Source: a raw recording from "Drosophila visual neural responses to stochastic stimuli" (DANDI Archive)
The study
The authors image neurons of the motion-detection circuit in the optic lobe of living fruit flies viewing visual stimuli. They alter ion channel expression in single cell types to ask how the timing of excitatory and inhibitory inputs sets the speed tuning of motion detection. Mi1 is an excitatory medulla input to the direction-selective T4 (light-edge) cells.

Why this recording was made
It is one of many, from control flies and flies with a channel manipulation, collected to compare the visual responses of individual cell types. This female overexpresses the potassium channel slowpoke in Mi1. One panel shows two-photon fluorescence (930 nm excitation) of Mi1 axons with GCaMP6f, which brightens as calcium rises. The clip covers raw frames 1449-2228 of 11577, four averaged per movie frame (about 0.31 s each, 195 frames, 0-59.69 s). Times assume 13 Hz; the series header says 3 Hz, taken to be an error. The averaging can blur fast events. The stimulus shown during this clip is not stored; stripes or uniform flicker are probably stray stimulus light. Stored frames appear already motion-corrected, which can leave black margins and jumps. Smoothing is 1 px and contrast is fixed; bleaching is not corrected. Scale is not recorded, and orientation may be rotated or mirrored. The clip was not chosen for its content and may be uneventful.

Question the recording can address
Does fluorescence in the Mi1 axons change over this minute and, if so, where, when, and together or independently across the field?

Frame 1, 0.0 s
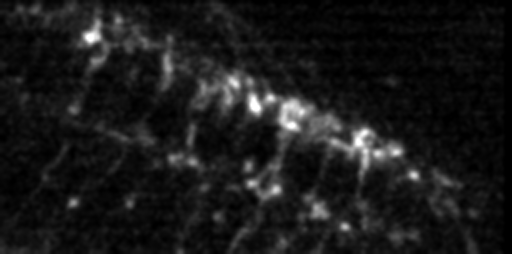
Mi1 neurons repeat once per visual column of the medulla, so neighbouring cells sample neighbouring points in space. In other work, light increments reduce glutamate release from the lamina neuron L1, which inhibits Mi1 through a glutamate-gated chloride channel. Relief of that inhibition is only part of the ON response: GABA receptors contribute, and Mi1 still responds when the channel is removed from single cell types alone [PMC6845231]. Mi1 then depolarises, calcium enters its terminals, and acetylcholine release excites T4 dendrites in layer M10. T4 compares this input with differently timed excitation and inhibition from other cells, so Mi1's kinetics help set its speed tuning. Slowpoke is a potassium channel opened by depolarisation and calcium together, and extra copies would be expected to curtail Mi1's depolarisation. GCaMP6f reports only the resulting calcium, and more slowly than voltage.

Here, clustered, varicose arbors form a continuous band. Thin neurites run from it, roughly parallel as columnar axons should, to a sparser tier of swellings. The band is probably the M9–M10 output terminals and the second tier perhaps M5 arbors, where Mi1 has dendrites [PMC7655108], though no layer marker confirms this. Terminals differ in brightness, and one cluster forms a ring around a dim centre; arbors at the far end of the band are dimmest. This single frame cannot separate resting calcium or ongoing activity from differences in expression, or from how much of each arbor lies in the focal plane. It serves as the baseline against which later changes can be judged.

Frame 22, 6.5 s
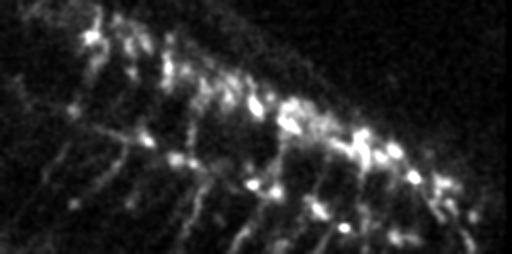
Mi1 calcium first falls across most of the array, then climbs in two steps as visual stimulation apparently begins. Central terminals and second-tier swellings lose about a third of their signal over roughly 3 s, probably as calcium from earlier activity is pumped out. The later recovery rules out bleaching as the main cause. Far-end arbors, dim until now, brighten first at 4.0–4.6 s, just as stray light outside the tissue begins to flicker from frame to frame. Central columns in both tiers follow at 4.9 s, dip by 5.5 s, and jump again by 6.5 s to about 1.4–1.8 times their starting level, as expected if depolarisation opens calcium channels throughout each cell.

The dark background does not brighten with the 6.5 s jump, so stray light cannot account for it. Two isolated swellings beyond the second tier brighten too, though proportionally less over the whole rise, so they are not a fixed reference. A small focal shift may contribute, since some arbors change shape. Flickering stimulus light is a plausible trigger: Mi1 is an ON cell, and neighbouring columns would share a wide-field flicker. Extra slowpoke has evidently not abolished Mi1 calcium signals; without a control, its effect on their size or timing cannot be judged.

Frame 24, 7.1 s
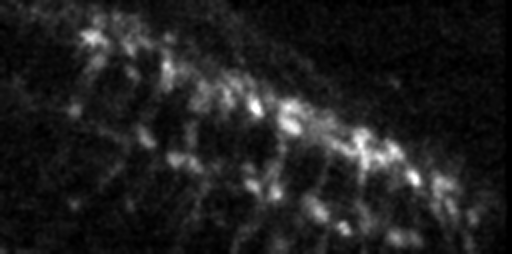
Mi1 calcium probably stays high while movement of the brain briefly lowers the signal. From 6.8 to 7.1 s central terminals, second-tier swellings and far-end arbors dim by only about 15–25%, and central columns remain well above their level when the rise began at 4.3 s. Closing calcium channels and calcium extrusion could end a shared response this way. GCaMP6f can decay over a few tenths of a second, and slowpoke-driven repolarisation would be expected to speed the fall, but nothing here isolates its contribution.

Movement accounts for much of the drop. As the arbors dim, they also soften and change outline: the ring-like cluster that is sharp at 6.8 s blurs, and the neurites beyond the second tier nearly fade out, while the main-band terminals remain fairly bright. The two isolated swellings also weaken, which suggests that a focal shift, or motion within the averaged frames, reduced signal everywhere. Stray stimulus light does not fall between these two frames, so no recorded dimming of the light explains the dip.

A small true decline remains possible, but this one dip does not show that the response has ended.

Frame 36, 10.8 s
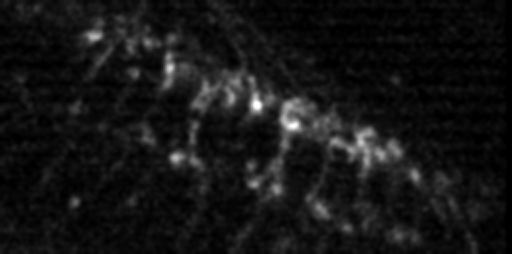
Mi1 columns separate in time as the flickering light stops. All are bright and sharp again at 7.7 s, and calcium declines only slowly until about 8.6 s. Stray light outside the tissue then loses its flicker near 9 s and settles into stationary stripes. Far-end arbors lose more than half of their signal between 8.6 and 9.5 s. Central terminals instead rebrighten by about a quarter at 9.5 s, and a column toward the opposite end peaks later still, at 10.2 s.

By 10.8 s both tiers are much dimmer, yet the ring-like cluster is crisp, so blur alone cannot explain the loss. Calcium extrusion after weaker excitation of Mi1 is plausible; slowpoke could help repolarise the cells, but its contribution cannot be isolated.

Because the same indicator fades within about a second in far-end arbors, the longer signal in other columns probably reflects continued excitation rather than slow GCaMP6f decay. Since columns map visual space, a spatial pattern on the screen could leave some points driven longer than others. That pattern is a guess, because steady stray light does not reveal what the fly saw.

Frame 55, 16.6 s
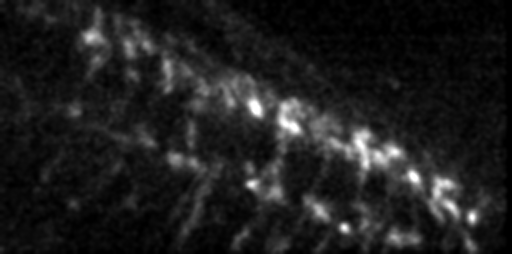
Mi1 calcium drains to its lowest level so far, then returns when the flickering light resumes. Central terminals lose about 40% more of their signal from 10.8 to 13.5 s, perhaps as excitation wanes and residual calcium is extruded; GCaMP6f alone would decay faster.

At 14.2 s, as stray light brightens, far-end arbors more than double within one 0.3 s step while central columns rise only about a quarter. All dip at 14.8 s, when stray light is at its darkest so far. Central terminals, second-tier swellings and several neurites then brighten more than twofold by 15.7 s, about 1 s behind the far end, consistent with depolarisation opening calcium channels throughout the cells. Rising in brighter light and falling in darker light is what an ON cell should do.

The far-end arbors are recognisable in the same arrangement when dim and when bright, so they gain calcium rather than tilting into focus. An isolated swelling outside the band does not brighten with them. By 16.6 s far-end terminals are at their brightest and the rest of the array is also high. This second onset comes about 10 s after the first, which suggests a repeated stimulus, though two events cannot establish a rhythm.

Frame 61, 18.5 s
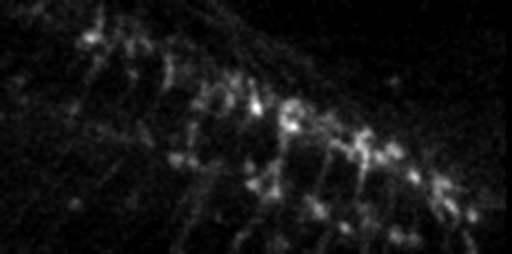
Mi1 calcium eases from its second peak but remains raised while the light keeps flickering. Between 16.6 and 17.2 s central main-band terminals lose about a quarter of their signal, and far-end and second-tier arbors dim too. Calcium then fluctuates, partly recovering at 18.2 s and dropping again at 18.5 s. That last drop falls in the same frame as a sharp dimming of the stray stimulus light, so part of it is probably a real response to less light rather than the end of the event.

Falling excitation, channel closure and calcium extrusion would produce such declines; slowpoke could hasten repolarisation, but its share remains unknown. Other work finds that Mi1 calcium rises transiently at a light step and settles to a plateau within about 2 s [PMC6845231], so a peak followed by a lower level could also reflect the cell's own adaptation.

Neurites linking the tiers are sharp at 16.9 and 18.5 s, so defocus does not explain the dimming in those frames. Calcium remains above its 14.8 s trough in every part of the array.

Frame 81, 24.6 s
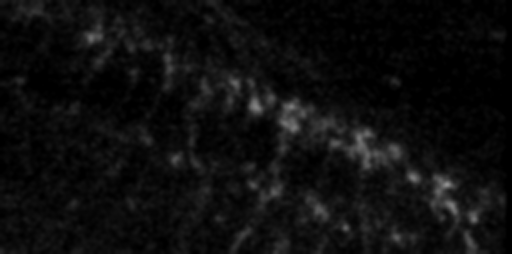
Mi1 activity leaves one end of the array and lingers toward the other once the flicker stops. As stray light becomes steady and striped near 19.4 s, far-end arbors fall to about a third of their signal between 18.8 and 19.7 s. Central terminals hold a plateau until about 20.6 s, then lose roughly 40% by 22.2 s. Columns nearer the opposite end brighten meanwhile: one roughly doubles by 20.9 s and stays high until 22.5 s, after its central neighbours have faded, then drops within about 0.3–0.9 s. The outermost terminals beside it do not share this rise.

Tilt is an unlikely cause, because this column brightens between neighbours that do not, and arbors keep their outlines. Columns probably receive differently timed input, as they would if a spatial pattern on the screen left some points in space driven longer. The slow central fall outlasts the quick far-end one, so it probably reflects waning excitation more than GCaMP6f decay; slowpoke's share remains unknown.

By 24.3 s far-end arbors rise again as the light starts to fluctuate, while central columns are still near their low at 24.6 s, when stray light is dark.

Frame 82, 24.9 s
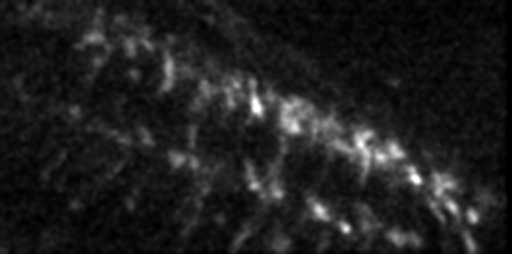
Mi1 calcium surges across the array within one 0.3 s step, just as the stimulus light apparently steps from dark to bright. Central terminals and second-tier swellings more than double, far-end terminals nearly double, and some connecting neurites brighten with them, as expected if a light increment depolarises whole cells and opens calcium channels; GCaMP6f can rise this fast. The ring-like cluster and its neighbours brighten in place.

Stray light outside the tissue also more than doubles, but that adds only about a tenth of the rise seen in the arbors, so it marks the likely trigger without accounting for the signal. Isolated swellings brighten modestly. The dim arbors at 24.6 s were already crisp, so refocusing is not needed to explain the step.

Far-end columns had begun to rise 0.6 s earlier, as the flicker resumed. Flicker has now begun near 4.3, 14.2 and 24.3 s, each time followed by a rise in Mi1 calcium, which makes a stimulus repeating about every 10 s likely. What the fly saw, and how much slowpoke shapes the response, remain unknown.

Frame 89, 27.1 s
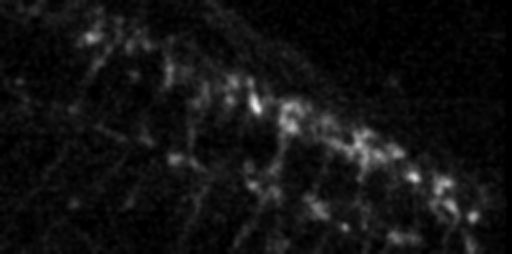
Mi1 calcium stays high for about 0.6 s, then partly falls in both tiers by 25.8 s and fluctuates at an intermediate level while the light keeps flickering. The ring-like cluster and forked arbor dim with recognisable outlines, and by 27.1 s they are crisp and their neurites are easy to trace, yet terminals remain about 30% dimmer than at 24.9 s. Defocus therefore cannot explain the fall; weakening excitation, calcium channel closure and extrusion probably do, with slowpoke's share still unknown.

The 25.8 s loss accompanies a drop in stray light, as expected for an ON cell. The brief rebound at 26.8 s does not: stray light is darkest then. Stray light averaged over 0.3 s is therefore only a partial guide to what drives these columns.

Two bright second-tier swellings dim by 25.2 s, before the main band. Calcium might clear sooner there, but a focal shift could do the same.

The abrupt rise and partial decline resemble the event after 14.8 s. A transient followed by a plateau is how Mi1 calcium responds to a light step in other work [PMC6845231].

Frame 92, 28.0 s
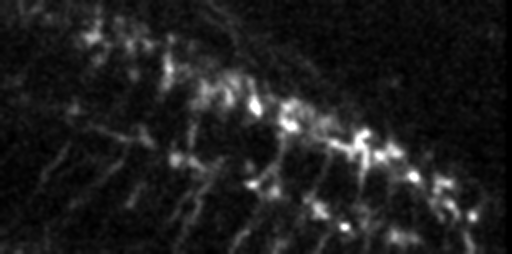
Mi1 calcium doubles in central columns within 0.6 s as stimulus light apparently returns after a dark spell. Stray light is low from 26.8 to 27.4 s, and central terminals reach a brief trough at 27.4 s. The light more than doubles at 27.7 s, and the ring-like cluster, forked arbor and second-tier swellings rise with it, reaching about twice their trough by 28.0 s. This is the sequence expected of an ON cell: lower calcium in the dark, then depolarisation and calcium entry in both tiers when light increases.

Movement exaggerates the change, because arbors and neurites are softer at 27.4 s and sharp by 28.0 s. The forked arbor changes from a diffuse cluster to a sharp trunk, and thin neurites emerge beyond the second tier. Those neurites carry the indicator too, so rising calcium would also make them visible.

Far-end terminals gain only about a quarter. They fell little in the dark spell, so their smaller rise may reflect different local input or a signal already high. Neither the exact stimulus nor slowpoke's share can be identified.

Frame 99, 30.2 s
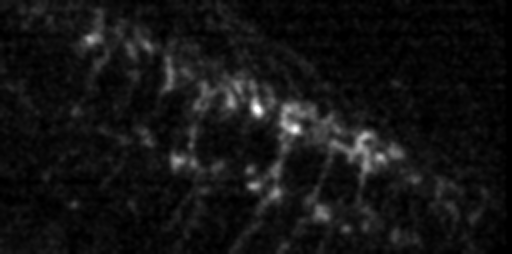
Mi1 calcium peaks at about 28.9 s, then columns fall in sequence as the flicker ends. A dip at 28.3 s coincides with a dark moment in the stray light, and the recovery at 28.6–28.9 s with a brighter one, so it is probably a real response rather than movement. At 28.9 s the ring-like cluster, forked arbor and second-tier swellings are bright together.

Stray light then turns steady, and its stripes reappear by 29.5 s. Far-end arbors lose about 60% of their signal between 28.9 and 29.5 s, while central terminals lose only about 20%. Those fade later, to about half their peak by 30.2 s, when the forked arbor and its neurites are dim but easily traced. Far-end arbors also remain visible in the same arrangement when dim, so falling calcium explains their loss better than tilt.

The far end likewise faded first near 9 and 19.4 s. Its columns apparently lose their drive when flicker stops, while others are driven for longer; visual space mapped across the array could produce this. The slow central fall, slower than the same indicator shows at the far end, suggests excitation that wanes gradually. Slowpoke's share remains unknown.

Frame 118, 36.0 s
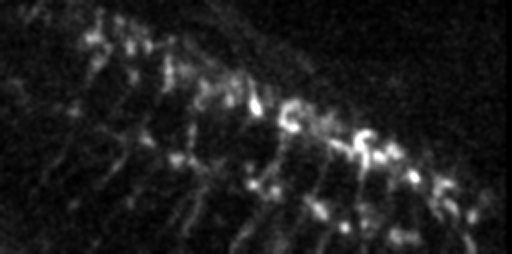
Mi1 calcium drains to one of its lowest levels by 33.2–33.8 s, then rises first in terminals at the far end, beyond the forked arbor, and later across the array. Flicker resumes in the stray light at 34.2 s, and in that one step far-end arbors more than triple, while central terminals rise by about half and stay there for a second. Central arbors are crisp at 35.1 s yet still fairly dim, so defocus cannot explain their lag. They climb at 35.4 s, and by 36.0 s the ring-like cluster, forked arbor, second-tier swellings and connecting neurites are about twice as bright as at 35.1 s, while an isolated swelling beyond the second tier weakens. This fits depolarisation reaching whole cells.

The far end leads by about 1.2 s. Far-end columns also led near 4.3, 14.2 and 24.3 s. They keep the same arrangement when dim and bright, so recurring tilt is unlikely to create the lead. Because columns map visual space, a stimulus reaching some points earlier, or local light more favourable there, could produce it.

Four flicker onsets, each about 10 s apart, support a repeating input; slowpoke's share remains unknown.

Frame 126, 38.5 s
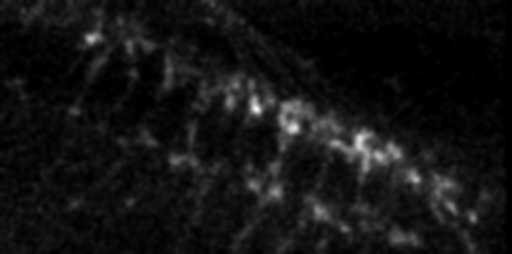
Mi1 calcium stays high for about 1.2 s after 36.0 s, peaks again at 37.2 s, then falls in both tiers by 38.5 s. The 37.2 s peak coincides with a bright moment in the stray light, and although arbors soften in that frame, the ring-like cluster and forked arbor gain signal, which blur alone would not do. Blur contributes to the dimming at 38.2 s, but by 38.5 s the forked trunk is recognisable again and still much dimmer.

The loss is broadly shared. Central terminals and second-tier swellings both lose about 35% between 37.2 and 38.5 s, and one column toward the opposite end loses more. Far-end terminals decline less over the same second, having begun earlier. By 38.5 s the stray light has dropped sharply. Weaker excitation as the stimulus darkens, channel closure and calcium extrusion probably explain the fall, with slowpoke's share still unknown.

The high phase outlasts the roughly 0.6 s after 24.9 s, so successive responses are not identical. A flicker sequence that differs between repeats could cause this without any change in the cells.

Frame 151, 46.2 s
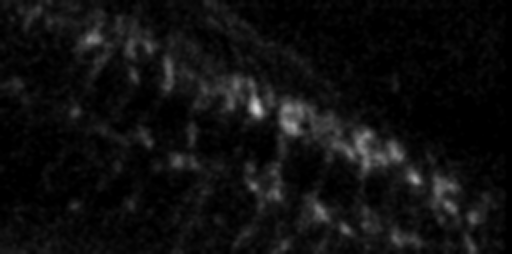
Mi1 activity again diverges between columns when the flicker stops. As stray light becomes steady near 39.4 s, far-end arbors lose about 40% within 0.6 s. Central columns do the opposite, climbing to a peak near 40.0 s; terminals just beyond the ring-like cluster nearly double. Second-tier swellings rise as well, as expected if depolarisation reaches whole cells, but terminals toward the opposite end stay flat. This is not uniform gain, nor simply a shared loss of input.

Calcium then drains to a low near 44.0 s. When flicker resumes at 44.3–44.6 s, far-end arbors more than double and central terminals follow closely, reaching about 2.4 times their low by 45.2 s. They partly fall by 46.2 s, when stray light is dark.

The far end thus follows the flicker phases closely for a fifth time, while central columns also respond after flicker ends. Differently timed input to different points in visual space is the likelier cause than tilt, because dim and bright far-end arbors share the same arrangement. Background stripes mark the steady phases without showing what pattern, if any, the fly saw. Slowpoke's share remains unknown.

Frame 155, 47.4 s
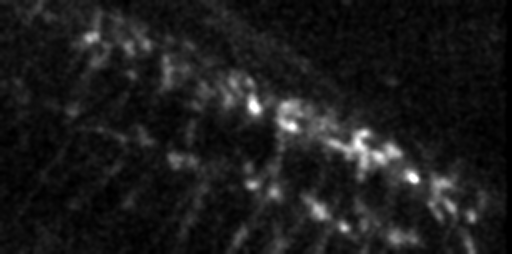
Mi1 calcium climbs together across the array, in both tiers, from 46.2 to 47.4 s as stimulus light apparently brightens from a dark moment. Central terminals and second-tier swellings gain about 75%, far-end terminals about 50%, and terminals at the opposite end about 40%. Renewed depolarisation opening calcium channels would explain this, and brighter light is the expected drive for an ON cell.

Focus contributes at the first step, by 46.5 s, because the forked arbor sharpens and thin neurites emerge beneath it and beyond the second tier. But the arbor is about as crisp at 46.5 s as at 47.4 s and is clearly brighter later, along with the lower part of the ring-like cluster and the small terminal beyond the fork. The neurites also carry the indicator, so their appearance partly reports calcium. A dip at 47.1 s is brief and reverses, and may be no more than frame-to-frame variation or movement.

Flicker continues throughout, so this rise belongs to the stimulus phase that began near 44.3 s rather than to a steady phase. Far-end terminals have not faded. Slowpoke's share remains unknown.

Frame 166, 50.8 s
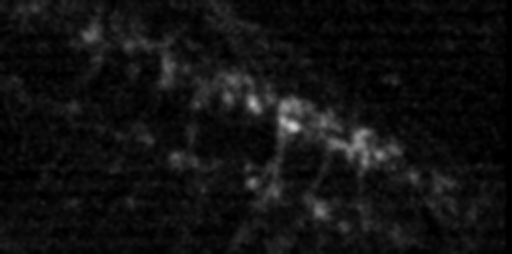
Mi1 calcium peaks near 47.7 s, then drains in sequence, first in the far-end columns. It eases while the flicker continues, to about 70% of its peak in central terminals by 48.9 s. As stray light turns steady and striped near 49.2 s, the small terminal beyond the forked arbor and the far-end terminals lose about half of their signal within 0.6 s. The ring-like cluster and forked arbor hold until about 50.2 s, then dim by a quarter by 50.8 s, along with second-tier swellings.

The fork and its neurite remain traceable at 49.5 s, and an isolated swelling outside the band does not fade in step, so waning excitation and calcium extrusion probably explain much of the loss. Slowpoke's share remains unknown.

Far-end columns have again brightened when flicker begins and faded when it stops, as expected if their part of visual space is driven mainly by the flicker. Their quick fall shows that GCaMP6f and calcium clearance can be fast in these cells, so the slower central decline probably reflects drive that continues for about another second. The small terminal smears as it dims, so some movement is mixed in, but the far-end arrangement is preserved.

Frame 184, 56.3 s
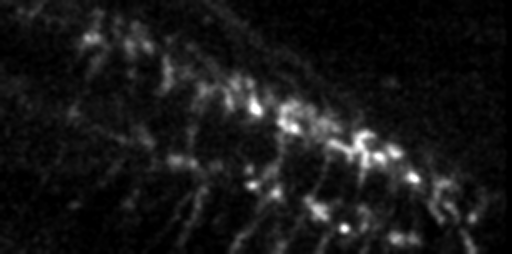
Mi1 calcium drains to another deep low by 52.6–53.5 s, then recovers first in the far-end columns and last across the whole array. Flicker resumes in the stray light at 54.2 s, and by 54.5 s the far-end arbors have more than doubled and the small terminal beyond the fork has tripled, with a neurite there also visible. The recognisable ring-like cluster and forked arbor rise only about a quarter and fall back by 55.1 s. Central arbors climb at 55.4 s, dip at 55.7 s when the light is dark, and surge in both tiers by 56.3 s, as expected if depolarisation opens calcium channels throughout each cell. Sharpening neurites suggest that focus adds something to this last step, but an isolated swelling beyond the second tier stays faint.

The sequence resembles 33.2–36.0 s, with a far-end lead of about 1 s; at other flicker onsets the lead was as short as 0.3–0.6 s. Input reaching those columns earlier is plausible. Tilt is less so, because far-end arbors keep their arrangement when dim and bright.

A sixth flicker onset 10 s after the last confirms the repeat, while the varying lag suggests that the light sequence differs from one phase to the next. Slowpoke's share remains unknown.

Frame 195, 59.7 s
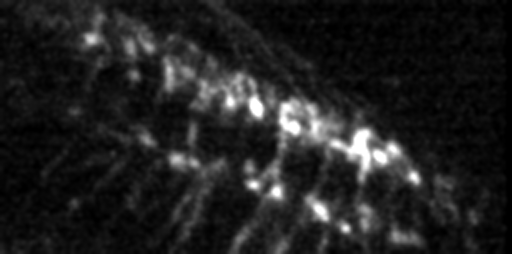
Mi1 calcium falls to a lower, fluctuating level after 56.3 s, rises again at 58.2 s, then surges in central columns by 59.4–59.7 s. The losses at 56.9 s are partly movement, because arbors soften. The one at 58.5 s follows bright light at 57.8 s and falls in a dark frame, so it is probably a real response to less light. At 57.8 and 59.1 s the forked arbor and ring-like cluster are crisp yet dimmer than at 56.3 s, so weaker excitation and calcium extrusion probably contribute.

Between 59.1 and 59.7 s central terminals and second-tier swellings brighten by about 70–80% with similar outlines, and the brightest saturate, so the true gain is larger. Terminals nearer the opposite end roughly double, but the outermost one gains only about a fifth. This is good evidence for renewed depolarisation in many cells.

Far-end terminals and their neurite lose about a third in the same steps, as the flicker apparently ends. Opposite changes in neighbouring columns point to differently timed input, as after flicker near 19.4 and 39.4 s. The neurite fades with its terminals, as it should if calcium falls throughout those cells.

Over this minute Mi1 calcium varies largely together while the light flickers and differently across columns when it stops. The exact stimulus and slowpoke's share remain unknown.

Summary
Mi1 neurons, one per visual column, relay brightness signals to T4 motion detectors. In other work, light increments relieve L1's glutamatergic inhibition, with GABA receptors also contributing [PMC6845231]; Mi1 depolarises, and calcium entry drives acetylcholine release. Slowpoke, a voltage- and calcium-gated potassium channel, should curtail that depolarisation.

Here Mi1 calcium rose and fell repeatedly in both arbor tiers, probably M9–M10 terminals and perhaps M5. Stray light outside the tissue shows that stimulation alternated about every 5 s between flicker (from about 4.3, 14.2, 24.3, 34.2, 44.3 and 54.2 s) and steady light. Far-end arbors followed this closely, rising two- to threefold at each onset and losing half or more within about 1 s of most offsets. Central columns rose 0.3–1.2 s later in each flicker phase and fell more slowly, with lows near 13.5–14.8, 24.6, 33.5, 44.0 and 53 s. After some flicker phases they brightened again (9.5, 20.6, 40.0 and 59.7 s) while far-end arbors faded.

During flicker, many calcium dips and rises matched darker and brighter light, as expected of an ON cell, although the match was only moderate. Extra slowpoke did not abolish Mi1 calcium signals; its effect on their size or timing is unknown.

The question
Largely answered. Fluorescence clearly changes in both tiers, mostly together while the light flickers: the array more than doubles within 0.3 s at 24.9 s, when stray light steps up. It changes independently when flicker stops. The far end falls first, central columns about 1–2 s later, and one column toward the opposite end stays bright until 22.5 s, after its neighbours have faded.

Movement blurs some frames, notably 7.1 and 56.9 s, but far-end arbors keep the same arrangement when dim and bright, so tilt does not explain their cycle. Neurites that appear and fade with them carry the indicator too. Without the stimulus record or a matched control fly, the movie cannot show what pattern was seen or what slowpoke does.

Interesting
1. Far-end columns tracked the flicker phases, while other columns began later and outlasted them. The columns probably view different parts of the screen, or a pattern crosses visual space. I am confident of the timing, with low to moderate confidence in the cause. Mapping each column's receptive field and aligning traces to the stimulus record would test it.

2. The flicker seems to follow a sequence that repeats after about 40 s: stray light correlates with itself at that delay more than at any other tested, and the calcium responses beginning near 4 and 44 s are alike. Mi1 may thus be reporting the same random light sequence reliably. Confidence is moderate, as only 20 s of overlap exist. Averaging over the full recording would show it.

3. Central calcium took 1–2 s after flicker stopped to fall halfway, while far-end arbors did so almost at once, with the same indicator and cell type. The slow fall therefore probably reflects continuing drive rather than GCaMP6f decay or slow clearance. Confidence is moderate. Brief flashes with simultaneous voltage and calcium imaging, with and without extra slowpoke, would separate drive, clearance and repolarisation.

